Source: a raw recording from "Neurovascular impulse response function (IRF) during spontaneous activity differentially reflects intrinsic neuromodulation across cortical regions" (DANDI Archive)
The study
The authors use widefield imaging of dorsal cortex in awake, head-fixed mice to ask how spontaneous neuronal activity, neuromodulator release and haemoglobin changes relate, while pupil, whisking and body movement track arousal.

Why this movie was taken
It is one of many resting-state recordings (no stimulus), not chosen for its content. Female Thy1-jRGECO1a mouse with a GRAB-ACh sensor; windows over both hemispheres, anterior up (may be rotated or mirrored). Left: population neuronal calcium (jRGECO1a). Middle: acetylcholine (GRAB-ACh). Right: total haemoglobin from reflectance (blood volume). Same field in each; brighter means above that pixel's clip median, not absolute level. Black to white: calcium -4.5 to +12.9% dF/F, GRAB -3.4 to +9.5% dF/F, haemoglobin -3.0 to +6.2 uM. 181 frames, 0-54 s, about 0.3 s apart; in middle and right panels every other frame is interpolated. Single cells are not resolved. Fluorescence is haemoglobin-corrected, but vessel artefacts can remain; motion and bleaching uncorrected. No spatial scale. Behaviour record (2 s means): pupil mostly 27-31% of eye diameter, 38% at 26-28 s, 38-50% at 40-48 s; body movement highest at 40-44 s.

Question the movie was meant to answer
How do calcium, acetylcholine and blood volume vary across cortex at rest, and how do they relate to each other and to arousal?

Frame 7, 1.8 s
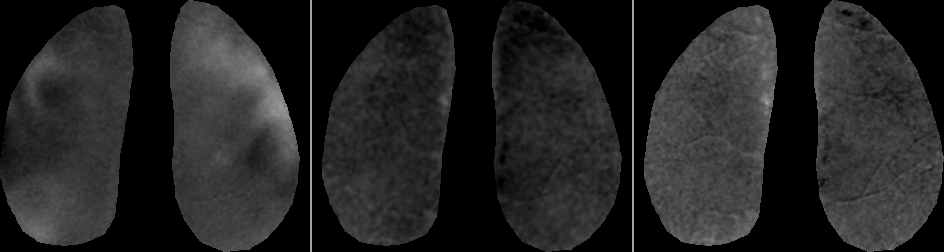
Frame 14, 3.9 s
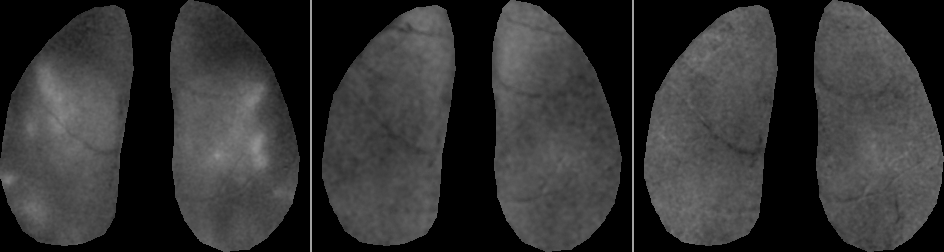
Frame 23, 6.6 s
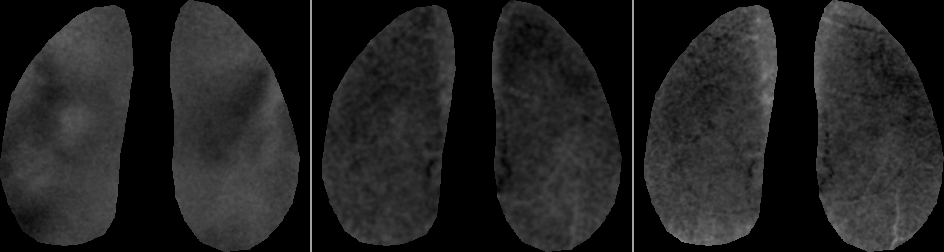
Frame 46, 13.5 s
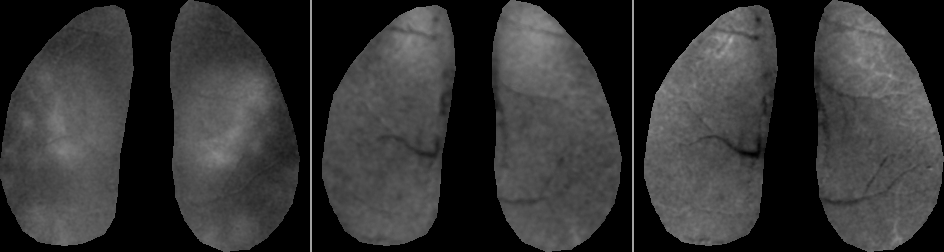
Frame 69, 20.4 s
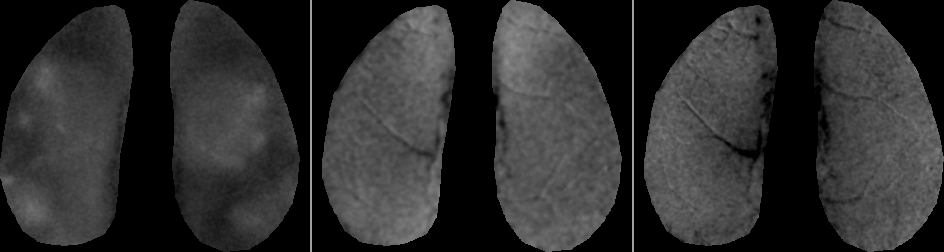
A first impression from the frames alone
A small midline structure loses haemoglobin signal with arousal and stays depleted while neighbouring draining veins refill. Seen: a compact spot at the medial edge is bright in quiet, low-acetylcholine frames (1.5, 1.8, 3.0, 7.5, 12.3, 36.9 s) and dark at 13.5, 20.4, 26.1, 39.6 and 41.4-44.7 s. At 27.0-27.6 s it is still dark although the larger veins are bright in acetylcholine, and it is dark at 47.7 s when the draining vein is filled. It therefore does not simply follow those veins, as the notes' single midline-and-joining-vein event implies. Known: in other awake mice dural vessels constrict during locomotion. Inference: it may be a dural or bridging vessel that constricts or is compressed, and could act as an unplanned arousal or intracranial-pressure indicator.

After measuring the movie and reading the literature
Midline spots empty together with neighbouring veins
In two recordings of one resting mouse, small spots beside the brain's midline lost blood signal together with a neighbouring large vein in 18 of 22 dips, and in one large arousal one spot stayed low for about two seconds while the vein refilled, much as already described in running mice for vessels of the brain's outer covering.

Vessel layer, pressure and registered 10 Hz reflectance could not be tested, and the arousal link failed in the same mouse's second recording. The claim is narrowed accordingly.

Cortical blood leaves the dorsal brain through large veins that reach the midline and enter the superior sagittal sinus, where dural vessels also gather. The reader noticed a midline spot that darkens in the haemoglobin map with arousal and stays dark while veins refill.

The spot exists. Its quiet-time variation exceeds that of all 269 comparison discs, and the cited bright and dark frames check out. It is not one structure: it has companions in front and a bilateral band, and the second recording shows a beaded row.

Mostly it follows the neighbouring vein. Dips are shared in 10 of 13 runs, against 3.2 expected, and in 8 of 9 in the second recording, against 2.7. Separation comes chiefly in one large arousal: at 43-45 s the spot is at -2.5 uM and the vein at +2.8. Spot-low, vein-high samples number 7 of 91 here and 1 of 91 in the second recording, where the spot then overshoots to +2.7 uM. The opposite combination occurs in 4 quiet samples.

Acetylcholine anticorrelates here (r=-0.47; -0.34 from cortex far from the edge) but not in the second recording (-0.07; -0.01). Counted by event, high acetylcholine accompanies 8 of 13 and 6 of 9 dips, at or within chance limits.

The data processing could contribute. Median subtraction makes 'bright' relative, the display floor clips 8 of 91 samples, alternate frames are interpolated, and 0.6 s sampling could alias breathing or pulse into one-sample dips. None of these easily makes the several-sample reversal at 43-45 s. Motion explains 26% of the spot's variance, slightly above chance; out-of-plane motion beside the bone remains possible. The excerpt was not chosen for content, but one large arousal is one event.

I infer parasagittal dural vessels or sinus tributaries that empty with the draining veins, perhaps by compression, and that lack the later cortical refill. Three bilateral movies from two other mice show the edge band but no discrete spots.

The nearest work opened, PMC11931294, already reports both the joint early fall and the divergent recovery of meningeal and draining veins during locomotion; Gao and Drew saw dural constriction with pial dilation. What remains is one resting mouse showing the joint dip without a treadmill, alongside calcium and acetylcholine. The dataset record does not mention it; the source article was not found. It is a modest instance of a known response, and not supported as an arousal gauge.

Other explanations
A. Image displacement or window-edge artefact (about 15% as main cause). For: embossed vessels and speck show motion; motion terms explain 26% of spot variance (null mean 14%, 95th percentile 23%); the spot lies about 4 px from the mask edge. Against: single-signed round dark change; speck r=-0.12; ACh relation -0.42 after motion terms; the y=20 spot is an isolated minimum inside the mask. Out-of-plane motion not excluded.
B. Ordinary draining-vein network with no distinct behaviour (about 30%). For: 18 of 22 joint dips; edge plus vein explain 76% of spot variance and the remainder has no ACh relation (r=-0.12); divergence mostly one episode. Against: sign reversal at 43-45 s; the vein term in that fit also carries motor hyperaemia.
C. Arousal-driven active constriction (about 15%, overlaps the best explanation). For: ACh r=-0.47 and prolonged lows in this clip. Against: r=-0.07 in the other run; single-sample dips.
D. Aliased breathing or pulse (about 20% as a contributor). For: 34% and 47% of spot power lies above 0.3 Hz; most dips last one sample. Against: clusters at 39-41 and 43-45 s span several samples. Not testable at this sampling.
E. Haemoglobin correction leaking into ACh. Against: the relation survives in cortex over 30 px from the edge (-0.34), though weaker than near the edge (-0.45).

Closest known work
NEAREST: PMC11931294 (opened; Eyre et al. 2025). In awake head-fixed mice, locomotion causes an early HbT fall in midline draining veins and meningeal vessels; the draining vein then exceeds baseline and the meningeal vessel does not; the meningeal fall is larger and faster (Fig. 4 by its text). They suggest compression by intracranial pressure. Same: modality, joint dip, divergent recovery. Different: treadmill locomotion, 9-12-month-old wild-type and disease-model mice, thinned skull, no neural or ACh signal, 57 sessions from 21 mice. Left as new: the joint dip in one resting mouse without a treadmill, with simultaneous calcium and ACh, and several discrete parasagittal spots.
PMC4181491 (opened; Gao and Drew abstract): in locomotion 29 dural vessels constricted, 8 did not respond, 3 dilated; pial vessels dilated. Same: opposite directions. Different: resolved vessels, no midline structure.
Gao and Drew's full paper with pressure recordings: known only through PMC11931294, not opened.
PMC6893036 (not opened; opening seen): PMC11931294 says its Fig. 2f appears to show a similar draining-vein response.

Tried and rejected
Spot minus adjacent tissue gave pupil r=-0.84: rejected, because the adjacent cortex dilates. Edge minus inner vs GRAB-ACh is negative in four of four bilateral ACh movies (-0.75, -0.40, -0.64, -0.62) and positive in the GRAB-NE one (+0.46), but the edge itself is 0.02, 0.22, 0.10, 0.36, so inner dilation drives it. Lags peaked at 0 s throughout; 0.6 s sampling cannot order events. Motion regression did not abolish the ACh relation. Slow spot vs slow motor-area HbT: -0.50 here, +0.45 in the second run. Event count of dips against ACh: marginal, then absent.

